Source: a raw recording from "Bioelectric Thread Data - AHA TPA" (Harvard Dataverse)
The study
The authors make bioelectric threads, Matrigel-coated fibrin threads seeded with human iPSC-derived cardiomyocytes (WTC-GCaMP6f line) plus 5% human cardiac fibroblasts, meant to carry excitation between pieces of heart tissue. They vary cell density, cell purity and maturation protocol.

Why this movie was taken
It is one of several culture videos of threads differing in age, purity, density or conditioning. This thread carries purified cardiomyocytes, day 5 after seeding. No stimulation is recorded, and use of a contraction blocker is not recorded. It is a single brightfield view converted to grey; there is no fluorescent marker, so calcium and voltage are not reported and only shape and movement can be seen. Filmed through a microscope with a consumer camera at 29.97 frames/s: 309 frames, 33.4 ms apart, 0-10.28 s, the whole recording. Shrunk from 1920x1080, fixed contrast, gamma 0.7. Pixel size is unknown and magnification differs between movies. Shifts of the whole field may be stage or camera shake.

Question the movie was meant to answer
What does a purified-cardiomyocyte thread look like at day 5, and does any part of it move without recorded stimulation; if so, where, when and how regularly?

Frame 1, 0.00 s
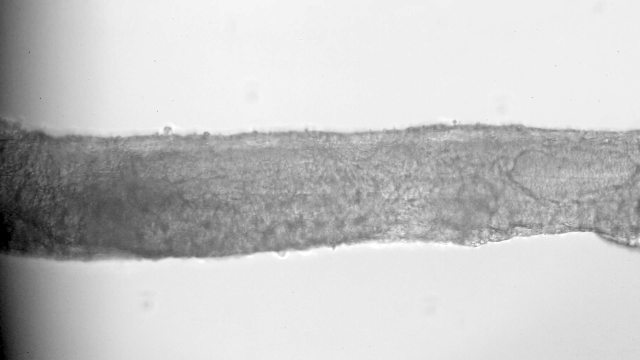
The living part of this thread is a layer of human iPSC-derived cardiomyocytes, with about 5% cardiac fibroblasts, grown on a Matrigel-coated fibrin core. In such tissue, an action potential opens L-type calcium channels, the sarcoplasmic reticulum releases more calcium, and the sarcomeres shorten until calcium is pumped away. Gap junctions pass excitation between neighbours, and immature iPSC-derived cardiomyocytes often fire on their own, so a well-coupled thread can beat without a stimulus. Fibroblasts typically lay down and remodel matrix, which helps cells grip the core and transmit force. The recording asks whether this happens at day 5; brightfield can reveal shortening but not electrical activity that fails to move the tissue.

The cells already appear to form a nearly continuous cover, since the cord is granular along its length with few separate cell outlines. The denser patch near the thicker end scatters or absorbs more light and is probably where cells are piled deeper. Near the narrower end, a smooth-textured oval with a sharp border may be a gap in the cover exposing fibrin, or a fold or void in the core. A few rounded bodies on the surface are probably loosely attached or dying cells. One frame cannot tell whether the tissue is resting or contracting.

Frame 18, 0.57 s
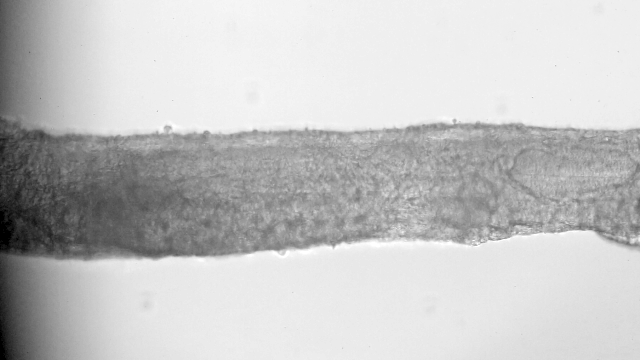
The thread probably begins a spontaneous contraction at the very end of this interval. The tissue holds almost still until 0.47 s. From about 0.50 s the whole visible stretch lifts sideways, by about 1% of the cord's width at 0.57 s. The thick end and the tissue around the oval rise by nearly the same amount, and the creases and mottles keep their arrangement, so the cells are being carried with the cord. Beside the dense patch the layer is also just starting to slip lengthwise toward the thinner end.

Onset within about 0.1 s suits sarcomere shortening after an action potential and calcium release, and is too fast for migration or matrix remodelling. A cord that is pulled from one region tends to bow as a whole, so an equal lift does not say where the pulling cells are. It would also fit a nudge to the stage. Lengthwise deformation of the cell layer, and then a return and repeat, would favour a beat.

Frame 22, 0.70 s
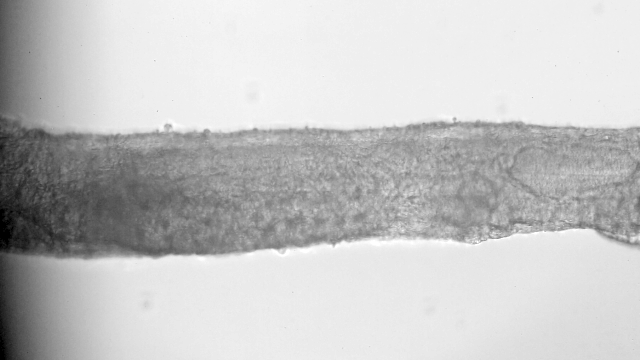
The thread is still contracting, if this is a beat: the sideways lift more than doubles in 0.13 s, to a little over 2% of the cord's width at 0.70 s. The movement is fastest around 0.6 s and only starts to slow toward 0.70 s, and nothing returns. A steep rise that then slows would fit rapid cross-bridge recruitment while calcium is high, though the calcium itself cannot be seen here.

The cell layer beside the dense patch now slides lengthwise toward the thinner end, by about a quarter of one percent of the cord's width, while the tissue around the oval has barely moved in that direction. A shift of the stage would carry both equally, so this small difference is a sign of deformation in the thread. The oval's end lifts as much as the rest, but that may only be the fibrin core carrying it; it is not evidence of excitation there.

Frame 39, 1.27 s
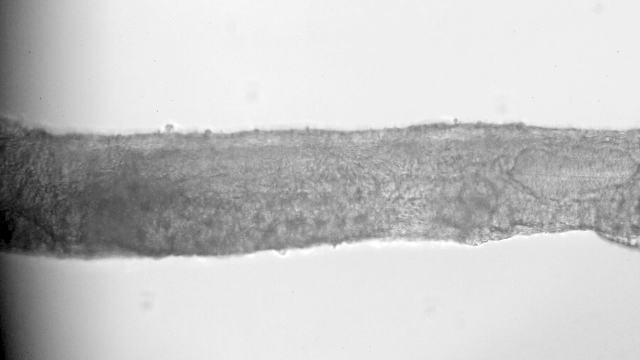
The thread reaches the height of its contraction and begins to come back. The sideways lift peaks near 0.9 s at about 3% of the cord's width, then reverses, and more than half of it is undone by 1.27 s. Meanwhile the tissue keeps moving lengthwise toward the thinner end: by about 1.2 s the layer beside the dense patch has slid more than 1% of the cord's width, over twice as far as the tissue around the oval, which also started later. The mottled layer between them is therefore squeezed together, by roughly 0.2% on average.

Sarcomeres shortening between those two regions could draw the layer together like this, and a pure stage shift could not. Surface bodies on the margin change their spacing much less, so part of the difference may instead be tilting or shear of the layer over the fibrin core. Because lengthwise displacement is still growing while the lift reverses, the sideways return is probably a change in how the cord bends, not simply relaxation. The dark patch by the oval looks more ring-like from 1.00 s, which probably reflects focus or compression.

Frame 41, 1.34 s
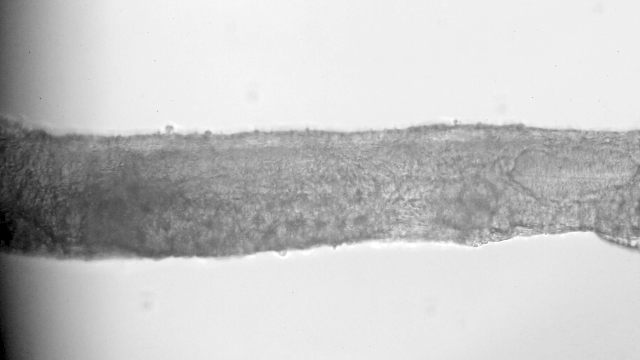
The thread is swinging back fast, not slowly: in two frames it recovers about 1% of its width sideways and by 1.34 s lies almost at its starting line. The end with the oval is slightly ahead of the thick end, so the cord is unbending or pivoting as it returns. Lengthwise, the tissue is still held near its full displacement toward the thinner end, and the layer beside the dense patch remains displaced about twice as far as the layer by the oval.

If cardiomyocytes produced this, tension has probably not yet gone, because the lengthwise squeeze persists while the sideways position is nearly recovered. Calcium removal by SERCA and the sodium-calcium exchanger would be expected to release that squeeze next. A simple sag of the thread or a stage drift does not account for two regions of the same cord being displaced by different amounts.

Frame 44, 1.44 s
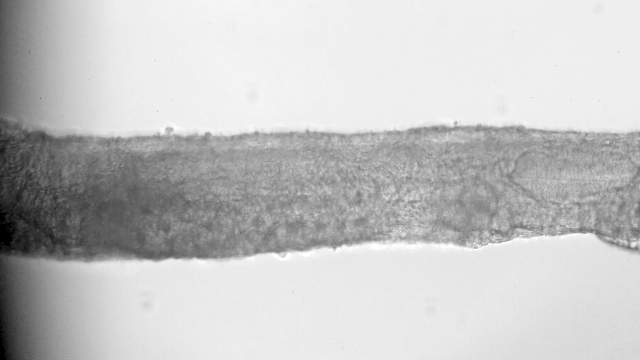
The thread passes through its starting line and keeps going. Between 1.34 and 1.44 s it moves more than 1% of its width, so it now lies on the opposite side from the lift. This is the same excursion continuing, with no second contraction. The layer beside the dense patch has begun to slide back toward the thicker end, while the tissue by the oval is only reaching its furthest point toward the thinner end, so the squeeze between them is easing.

Easing of the lengthwise squeeze is what relaxation should look like, as cross-bridges detach and the stretched matrix recoils. Crossing the resting line needs another explanation: at this size in culture medium a passive cord should creep back to rest without swinging past it. Cells on another side or stretch of the core may still be pulling, or layers may be relaxing unequally; both are guesses.

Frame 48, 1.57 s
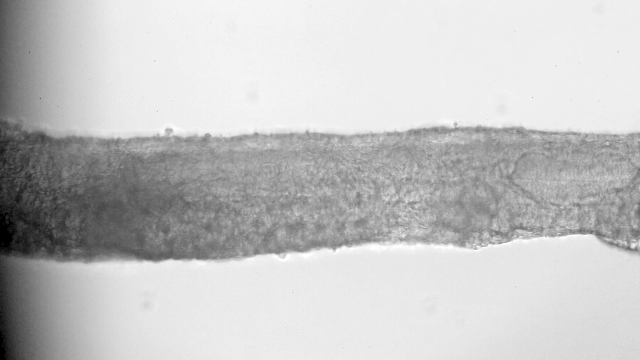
The thread is relaxing lengthwise but is not yet at rest. By 1.57 s it has swung about 2% of its width beyond its starting line, slowing as it goes, with the thinner end further out than the thick end. The layer beside the dense patch has slid back by about a third of its displacement and the tissue by the oval by rather less, so the difference between them is under half of its peak.

A release spread over several tenths of a second suits calcium being pumped away and the matrix recoiling. The unequal swing of the two ends means the cord tilts as well as shifts, and its texture softens slightly because parts of it move through focus. About 1.1 s after onset the cells have not finished one cycle, so a beat interval cannot yet be judged.

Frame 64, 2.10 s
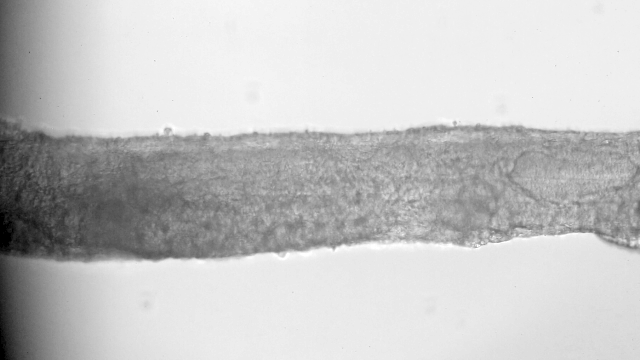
The thread completes its swing and settles back; no second contraction starts here. It reaches its furthest point on the far side near 1.7 s, at about 2% of the cord's width, and by 2.10 s well over half of that has gone. The thinner end swings furthest, nearly twice as far as the extreme thick end. Lengthwise, the tissue beside the dense patch and by the oval is back almost to where it began, and the squeeze between them has nearly vanished.

The lengthwise recovery, complete within about 1.6 s of onset, fits cardiomyocytes lowering their calcium and letting the layer re-extend. The slower sideways settling probably reflects the viscoelastic fibrin and matrix easing the cord back to its resting line. A sharpening and blurring of mottles at 2.00 s comes with no jump in position, and is probably compression. What has been seen is one out-and-back excursion, so rhythm is still unknown.

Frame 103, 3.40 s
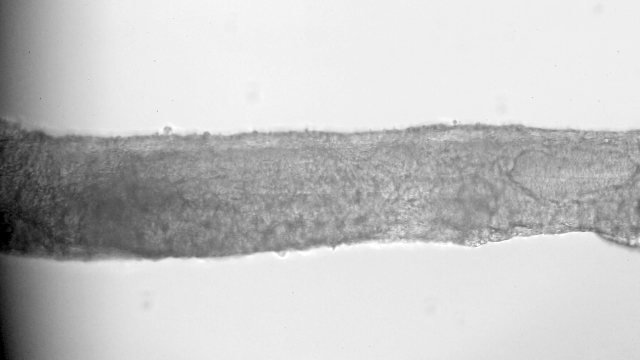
The thread settles to rest and then stays quiet. What remained of the sideways swing at 2.10 s fades to less than half of one percent of the cord's width by about 2.5 s, and by 3.40 s the whole stretch lies where it began the recording. The layer beside the dense patch and the tissue by the oval are also back at their starting positions along the cord, so the squeeze between them has been fully reversed.

Return to the same resting arrangement makes a lasting change in the tissue, such as cells detaching or remodelling the matrix, unlikely. It fits an elastic core and matrix that recoil once cross-bridges let go. The decreasing speed of this last part suggests passive recoil slowed by viscous drag. Nearly 3 s have passed since onset without another excursion, so if this was a beat the interval is longer than that.

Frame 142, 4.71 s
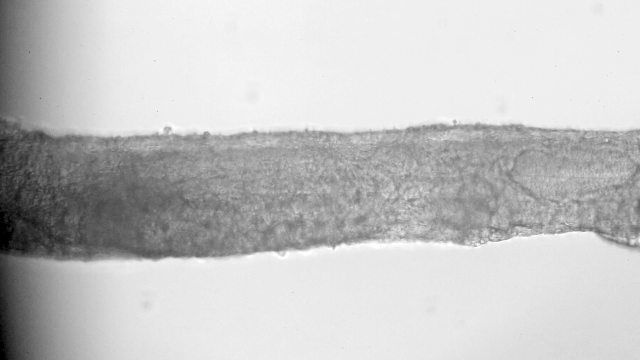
The thread shows no contraction over this 1.3 s and is mechanically quiet. The margins, the surface cells and the creases beside the dense patch hold their positions to 4.71 s, within about 0.3% of the cord's width. Its texture varies faintly in sharpness, without any pull.

The only excursion so far began near 0.5 s, so more than 4 s have passed without a repeat. Beating every one to two seconds can be set aside for this stretch. In another study, stem-cell-derived cardiomyocytes on fibrin microthreads beat at about 0.84 Hz at day 7 [PMC6004416], but cardiomyocytes taken from fibrin-based heart tissue fired discontinuously at 0.08 to 0.7 Hz [PMC3197640], so a much longer gap would not be abnormal.

Stillness does not mean the cardiomyocytes are electrically silent. Pacemaker depolarisation could be slow, or calcium transients could occur with too little shortening to move the core. Brightfield cannot separate these possibilities.

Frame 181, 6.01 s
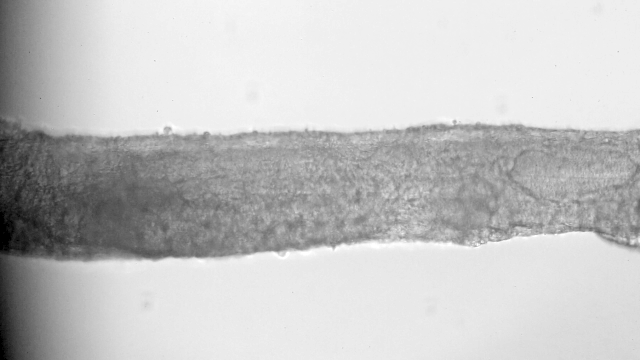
The thread stays mechanically quiet for another 1.3 s, with no contraction I can identify. The margins, the attached surface cells and the oval's border hold their positions through 6.01 s. The tissue in and beside the dense patch varies only faintly in sharpness, with no directed shift or recovery.

About 5.5 s have now passed since the excursion that began near 0.5 s, without a repeat. Any spontaneous activity is therefore sparse, or usually too weak to move the core.

One possible reason is electrical loading: in coupled cardiac tissue, a few pacemaking cells can be held below threshold by current draining through gap junctions into quiescent neighbours. Another is that cardiomyocytes dissociated for seeding often need days to rebuild junctions and aligned sarcomeres. Both are guesses here, and stillness cannot tell electrical silence from excitation without visible shortening.

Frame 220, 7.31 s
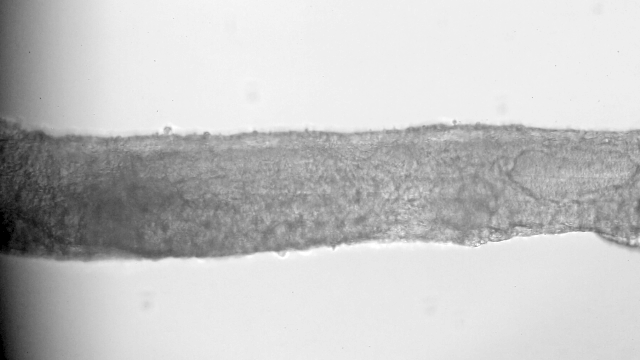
The thread remains mechanically quiet through 7.31 s, with no contraction I can identify. The margins, the surface cells and the oval's border keep their positions. Within the dense patch mottles blur and sharpen slightly, but nothing is pulled in one direction and then released. Slight focus change or video compression could account for that.

Nearly 7 s have passed since the excursion that began near 0.5 s. Any pacemaking here is therefore slow, intermittent or mechanically weak. In other iPSC-derived cardiomyocytes, lack of the inward-rectifier current (IK1) leaves the resting membrane depolarised and unstable and favours spontaneous firing [PMC6990378], so quiet tissue need not be unhealthy: it may be more stably polarised, or not yet well enough coupled and organised to shorten visibly. Those are guesses; testing whether this thread can be excited would need pacing or its GCaMP signal.

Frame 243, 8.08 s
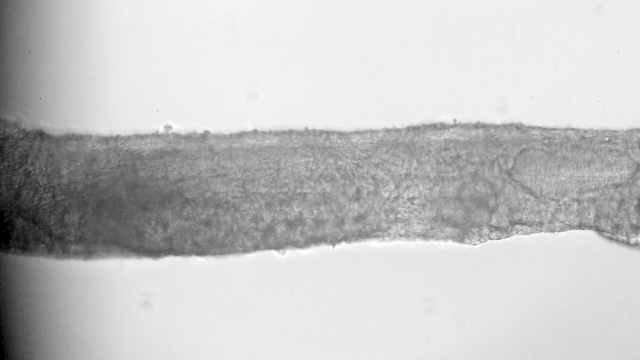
The thread begins a second excursion at the end of this interval, about 7.5 s after the start of the first, and it is probably a second spontaneous contraction. The tissue is still until 7.94 s. From about 7.97 s the whole stretch lifts in the same direction as before, by more than 1% of the cord's width at 8.08 s. The thick end and the tissue around the oval rise together, and the mottles keep their arrangement.

The layer beside the dense patch is already slipping toward the thinner end while the tissue by the oval has not yet moved that way, the same order as in the first excursion. A chance knock to the stage should not reproduce both the lift and this local lead. A slow pacemaker depolarisation in some cells, spreading through gap junctions, could set such a long interval, though no electrical signal is visible here. One interval does not establish a regular rhythm.

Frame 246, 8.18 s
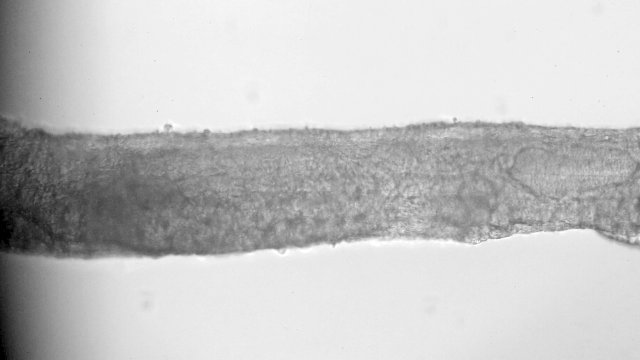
The thread is in the rising phase of this second excursion. It lifts another 1% or so of its width in 0.1 s, to about 2% at 8.18 s. The layer beside the dense patch keeps slipping toward the thinner end while the tissue by the oval has hardly moved lengthwise, so the mottled layer between them is again being squeezed together.

Cardiomyocytes shortening between the dense patch and the oval would do this. So might cells elsewhere that bend the cord and shear its surface layer over the fibrin core. A stage shift alone would not, because it would carry both regions equally. The blurred specks in the surrounding field stay put, but they may be on the optics, so they add little. No return is due yet: at this point in the first excursion the lift was still growing.

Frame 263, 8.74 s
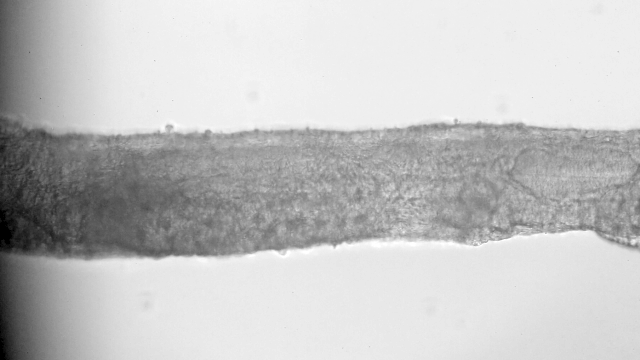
The thread reaches its full lift and starts back, following the course of the first excursion. The lift peaks near 8.4 s at about 3% of the cord's width, then reverses gradually at first and faster after 8.64 s, so that over half of it is gone by 8.74 s. Lengthwise movement toward the thinner end grows steadily throughout, to more than 1% of the cord's width beside the dense patch and less than half of that by the oval. The squeeze between them is greatest near 8.7 s.

A rise lasting about 0.7 s from onset is slow for a twitch, but action potentials in fibrin-based heart tissue can last from 0.26 to 1.2 s [PMC3197640], so sustained calcium and tension are plausible. The near-exact repeat of the first excursion suggests the same cells are driving the same length of cord. Whether they lie in this stretch or partly beyond it cannot be told.

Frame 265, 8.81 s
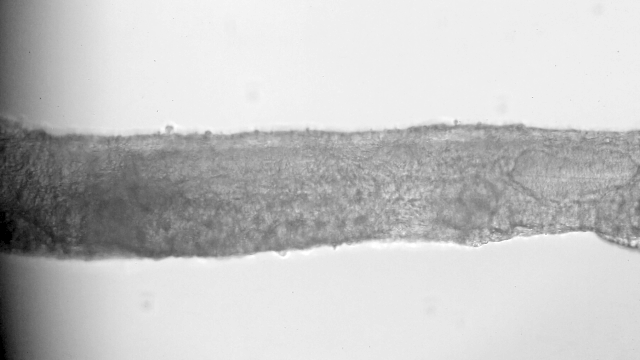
The thread swings back quickly: in two frames it recovers nearly another 1% of its width and by 8.81 s lies almost at its resting line. No new contraction is involved; this is the return limb of the second excursion. The end with the oval is again slightly ahead of the thick end.

Lengthwise the cells are only starting to let go. The layer beside the dense patch has just turned back toward the thicker end, while the tissue by the oval is still edging toward the thinner end, so the squeeze is beginning to ease. As in the first excursion, sideways recovery therefore comes before lengthwise release, which would fit a cord that changes its bend while its cell layer is still under tension. The dark patch by the oval varies in sharpness as before, which says nothing about local excitation.

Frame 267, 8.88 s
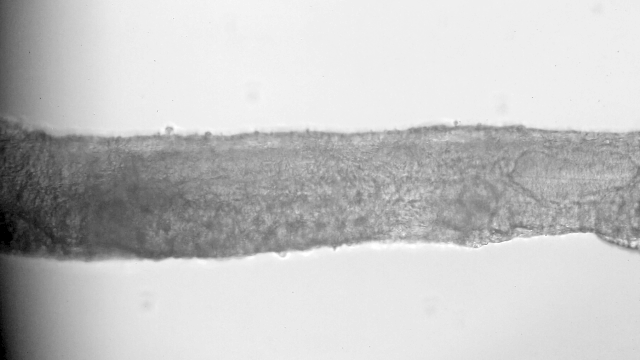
The thread crosses its resting line and continues to the other side. Between 8.81 and 8.88 s it moves about 1% of its width, with the thinner end further out than the thick end. The layer beside the dense patch is sliding back a little while the tissue by the oval is at its furthest toward the thinner end, so the squeeze between them is easing, as it did at this point of the first excursion.

Simple elastic recoil would bring the cord to rest and stop there, since a thread this small in medium has little momentum. A swing through the resting line suggests forces still acting, perhaps from cells on another side of the core or from layers relaxing at different speeds. The movement advances unevenly from frame to frame, which is probably how the video stores it, so it does not argue against smooth relaxation.

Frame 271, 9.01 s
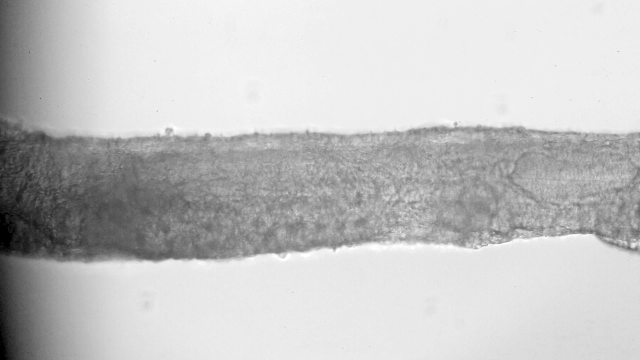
The thread is relaxing lengthwise while it finishes its swing. By 9.01 s it lies nearly 2% of its width beyond the resting line. The layer beside the dense patch has moved back by over a quarter of its displacement, the tissue by the oval by much less, and the squeeze between them has fallen to about half. Release over a few tenths of a second suits calcium removal by SERCA and the sodium-calcium exchanger, with the matrix recoiling.

The mottling beside the dense patch changes abruptly in the last frame without any jump in position. Such changes recur at multiples of half a second and are probably the video refreshing its stored detail. They are not beats, but they do not weaken the case for contraction either, because the movement itself is smooth, local in part, and has now repeated.

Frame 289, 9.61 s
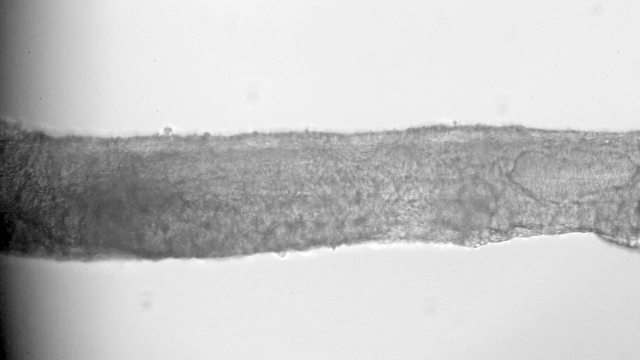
The thread completes its second swing and settles back. It reaches its furthest point beyond the resting line near 9.15 s, at about 2% of its width and again largest at the thinner end, then returns steadily, with less than a third of the swing left by 9.61 s. The layer beside the dense patch and the tissue by the oval slide back toward the thicker end to near their starting positions, so the squeeze is almost fully released.

No new contraction starts here; the shift toward the earlier lift is recovery. Its speed and course match the settling after the first excursion, which supports a single repeated event: cells contract, the layer re-extends as calcium falls, and the fibrin and matrix ease the cord to rest. Texture changes at 9.51 s fall on the half-second refresh and carry no sign of rhythm.

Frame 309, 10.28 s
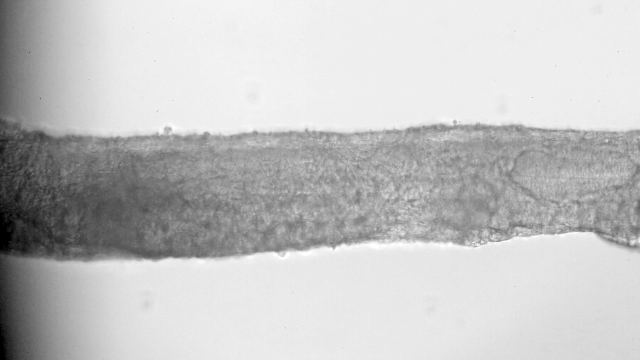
The thread ends the recording settling almost to rest, with no new contraction. The remaining sideways swing fades from well under 1% of the cord's width to about a quarter of one percent by 10.28 s, and the tissue beside the dense patch and by the oval is within a trace of its starting position along the cord.

Over 10 s, this day-5 thread made two nearly identical excursions, starting about 7.5 s apart, without recorded stimulation. In both, the layer beside the dense patch led and moved over twice as far along the cord as the tissue by the oval. Infrequent spontaneous contraction is the likeliest cause, since a shift of the stage would not deform the layer. It remains unproved without a contraction blocker or the GCaMP signal, and the pulling cells may lie partly outside the view. Two beats give one interval, so regularity cannot be judged. Cells between beats may be slowly depolarising or held quiet by their neighbours; neither is visible here.

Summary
The thread pairs a fibrin core with a nearly continuous layer of iPSC-derived cardiomyocytes and a few fibroblasts. In such tissue, an action potential raises calcium, sarcomeres shorten, and gap junctions pass excitation on. The core can also carry force to stretches that are not contracting.

Over 10.28 s the visible stretch made two nearly identical excursions, starting near 0.5 and 8.0 s. Each began with a sideways lift that peaked about 0.4 s later at 3% of the cord's width. The tissue then slid toward the thinner end, furthest at about 0.7 s beside the dense patch and 0.9 s by the oval. The cord swung about 2% of its width past its resting line, peaking 1.2 s after onset, and settled within about 2.5 s. The layer beside the dense patch started sliding sooner and went over twice as far as that by the oval, squeezing the layer between them by about 0.2%. Between excursions it lay still.

These are probably spontaneous contractions. A stage shift would not deform the layer, nor would chance disturbances repeat so closely. Texture changes at multiples of half a second are compression refreshes and not beats.

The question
The movie answers this in large part. It shows a nearly continuous, uneven cell cover on an intact cord (0.00 s). The whole visible stretch moves without recorded stimulation, most along the cord beside the dense patch. It moves at about 0.5–2.5 s and 8.0–10 s, and is quiet from about 3.4 to 7.9 s. That is one interval of about 7.5 s, so the rate is low and regularity cannot be judged. Other threads in the collection move more often without recorded stimulation: about every 4 s (unpurified, day 1), every 3 s (unpurified, day 3) and every second (purified, high density, day 7). Whether the pulling cells lie in view is unresolved.

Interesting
1. Local squeeze beside the dense patch. In both excursions the lengthwise displacement drops most steeply between the patch and the middle of the view, which may mark cells that shorten. I am confident that the displacement is uneven, but only moderately that it is shortening, because surface bodies change their spacing little and tilt or shear over the core could contribute. It is far below the 3.6% average strain reported on fibrin microthreads at day 7 [PMC6004416]. Imaging several depths with GCaMP, with and without a contraction blocker, would test this.

2. The slow, infrequent beat and its swing past rest. Discontinuous firing at 0.08–0.7 Hz and action potentials of 0.26–1.2 s occur in fibrin-based heart tissue [PMC3197640], so both the long interval and the slow rise are plausible. A passive cord should not cross its resting line, so cells on different sides of the core may pull or relax at different times; this is a guess. Minutes of recording at controlled temperature with calcium mapping would test rhythm and order.

3. The smooth, sharply bordered oval. It persists throughout and could be exposed fibrin, a fold or an internal void. I am confident it is a stable structure, but not which one. If it lacks coupled cells, excitation might have to detour around it. Confocal imaging of nuclei, fibrin and cardiac troponin, with calcium mapping, would test this.

